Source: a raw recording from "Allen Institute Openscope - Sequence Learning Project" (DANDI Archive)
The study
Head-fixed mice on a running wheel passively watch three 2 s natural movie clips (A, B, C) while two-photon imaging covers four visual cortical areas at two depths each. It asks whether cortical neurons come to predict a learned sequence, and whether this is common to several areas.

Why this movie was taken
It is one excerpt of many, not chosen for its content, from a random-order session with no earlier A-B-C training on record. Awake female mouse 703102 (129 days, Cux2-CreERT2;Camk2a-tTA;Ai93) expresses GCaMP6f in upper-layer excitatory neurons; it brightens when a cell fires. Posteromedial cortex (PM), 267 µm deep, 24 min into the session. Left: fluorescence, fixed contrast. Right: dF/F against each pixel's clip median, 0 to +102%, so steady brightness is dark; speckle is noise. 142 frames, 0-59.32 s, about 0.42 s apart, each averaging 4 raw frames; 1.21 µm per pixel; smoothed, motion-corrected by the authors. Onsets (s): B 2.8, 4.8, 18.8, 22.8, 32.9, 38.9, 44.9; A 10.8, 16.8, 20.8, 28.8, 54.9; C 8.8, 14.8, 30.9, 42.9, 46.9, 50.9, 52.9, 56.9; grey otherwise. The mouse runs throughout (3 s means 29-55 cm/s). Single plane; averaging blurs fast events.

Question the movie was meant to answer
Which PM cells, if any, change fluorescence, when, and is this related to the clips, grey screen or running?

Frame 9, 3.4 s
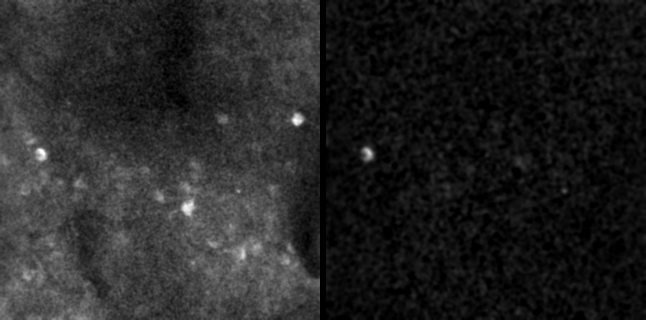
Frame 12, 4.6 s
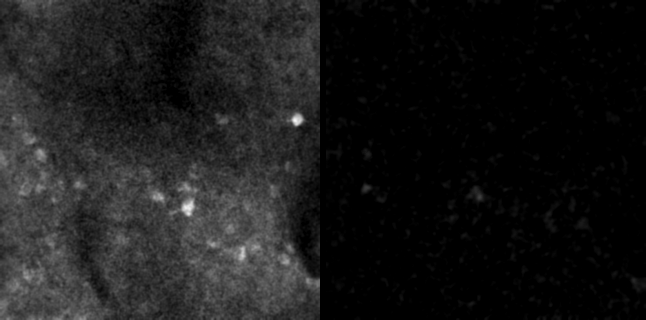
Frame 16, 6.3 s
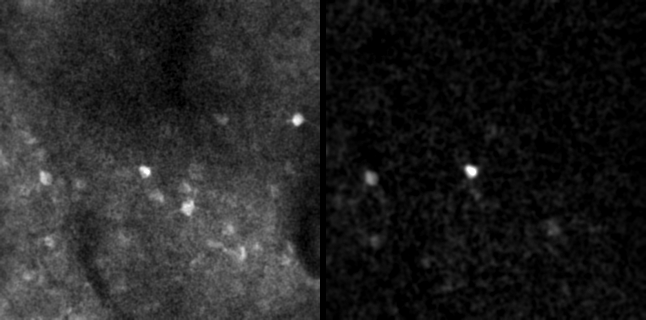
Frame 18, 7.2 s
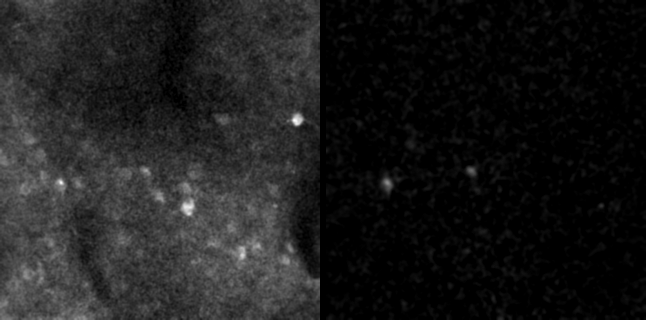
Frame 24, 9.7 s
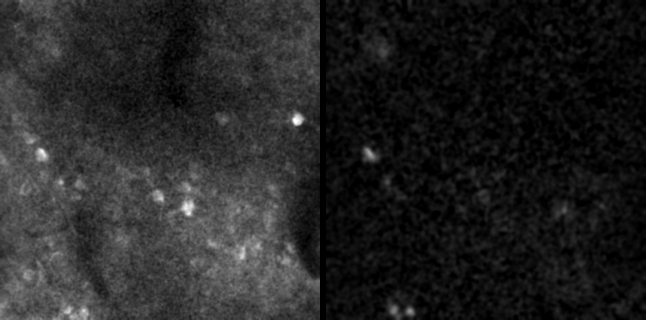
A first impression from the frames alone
A PM neuron bursts at a fixed delay of about 1.6 s after B or C gives way to grey, and stays silent in the one grey after A. The frames show six strong bursts, each beginning late in a grey period or within one frame of its end. Onsets at 8.4, 36.6, 42.5 and 50.5 s each fall about 1.6 s after B or C ended. The faint ring at 0.4 s also fits, being 1.6 s after the opening grey began. The soma stays dark in the grey after A (12.8-14.8 s). A conventional OFF response usually follows offset by tens to hundreds of milliseconds, so 1.6 s is unusually late. Inference: this could be a delayed, recurrently built offset response, an elapsed-time or expectation signal that peaks before the next 2 s slot, or a response to grey that depends on the preceding clip. One excerpt with a single grey after A cannot separate these.

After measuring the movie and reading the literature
A neuron that fires late on grey screens
In one minute from a running mouse, one visual-cortex neuron gave six bursts that began late in a grey screen or right at its end, but a fixed delay is not established, and its silence in the grey after clip A rests on a single trial.

Untested first: whether the preceding clip controls this cell needs many greys after A, and there is one; pupil and gaze are unavailable; a precise delay needs unaveraged frames and varied grey lengths. The test of delay regularity that could be run does not establish it: once one frame of blur is allowed, p is 0.08 or 0.25.

Seen: one PM soma bursts six times in a minute, by 76-97% in the steep frame, with tissue and control cells nearly flat and no meaningful motion. Its link to grey is the strongest of 77 regions. Bursts follow five of six complete greys, and the first burst comes in the opening grey. Four of five greys after B or C fit a 1.6-2.0 s delay; the fifth, after B, is silent then and fires at 3.8 s. The reported onset at 42.5 s is really at 42.9 s, where C begins. The brightest object at 8.4 s is another cell. Only one of these greys followed C.

Three other structures start 0.35-1.28 s into grey in five of five greys after B or C, each time before the soma, and none responds in the one grey after A. So that miss is not private to this soma. Nor is it global: a fainter grey-linked region (82,144) rose 1.5 s into that grey, and a large cell (289,167), not grey-selective, fired strongly at 1.1 s. The missed grey also overlaps the fastest running bin.

Elsewhere, eight LM regions and one V1 region prefer grey; no AM region passed the same threshold. At the one grey after A in LM, two regions rose strongly (0.63, 0.75 of maximum) while three stayed below 0.1; two of these three had also missed a grey after C. V1 cells responded after A. Onsets ranged from 0.2 to 2.2 s. A general veto by A is not supported; clip identity also has no shared meaning beyond this design.

Inferred: a late member of a grey-preferring population. Published stimulus-inhibited ramp-up cells in medial visual cortex are the nearest known kind, attributed to relaxation and not expectation; grey-selective V1 cells are also known. Against that mechanism here, no ramp precedes the 28.6 s burst and no clear suppression during clips is visible. Also against a pure grey account, 31% of drive falls in C, and weak halo rises (1.6-2.7 noise SD) follow five of five C onsets lacking a burst, so grey plus C may combine. What remains new is a single example, of modest interest.

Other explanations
1. Fixed-delay, elapsed-time or 2 s slot clock (about 10%). For: all six steep frames lie between -0.41 and +0.04 s of a slot boundary, including the 3.8 s case (an earlier draft said -0.3 s). Against: 1 of 5 greys breaks the delay, grey after A has no burst, and with blur the delay clustering is not significant.

2. Ordinary fast OFF response (about 5%). Against: 1.6-3.8 s delay.

3. Response to the clip after grey, or grey plus C combined (about 10%). For: 42.91 s coincides with C; 8.83 s coincides with C and 28.61 s precedes A by 0.2 s; 31% of drive is in C; halo drive rises weakly (99-166, noise SD 62) after 5 of 5 C onsets lacking a burst. Against: these are far below bursts (about 520-1300), and bursts at 36.6, 50.49 and the faint 0.42 s begin before any clip.

4. Arousal, gaze or running as main cause (about 10%). Speed versus drive rho=0.06 in 3 s bins, but the missed grey overlaps the fastest bin (55 cm/s). Pupil and gaze cannot be tested here.

5. Clip A vetoes the following grey: one event, confounded with 4.

6. Motion or neighbour bleed-through: rejected.

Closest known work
Nearest: PMC13496207 (opened). Same: passive mice including naive ones, two-photon layer 2/3 medial visual cortex, grey intervals; stimulus-inhibited 'ramp-up' neurons (17% of excitatory cells in random sessions), diverse kinetics, rising for about 4 s after stimulus onset, explained as relaxation and not prediction. Differs: brief audiovisual gratings, stationary mice, trial-averaged gradual ramps; here an abrupt burst without visible ramp.

PMC10849505 (opened). Same: grey-selective layer 2/3 cells (129, 9.4% on day 0), some activity about 300 ms into grey, other cells ramping to its end at 800 ms, before training. Differs: V1, gratings, short grey.

PMC12094227 (abstract only): firing ramps between images and through omissions. PMC10335829 (opened; no match for grey-screen terms).

Left as new: only a single-cell example in PM with natural clips, abrupt onset and long delay.

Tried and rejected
Motion and bleed-through: rejected. Same neuron as the bouton: unlikely, since the bouton peaked near 26 s with the soma dark until 28.6 s. Coarse running: no correlation. Matching to the training week: same field (r=0.73) but nearest soma about 5 px off, not used.

Failures: the a check detector missed V1 ROI (171,78) and most diffuse-ROI onsets; matched ROI sizes fixed the latter. In a check the soma's threshold was too lax (14 of 90 clip transitions passed), so those are not counted as bursts. The a check lag script failed and was redone.

Could processing create it? Not the bursts. Averaging four raw frames (0.42 s), uncertain time stamps and display saturation could create apparent agreement of delays. The one-minute excerpt gives a single complete grey after A.

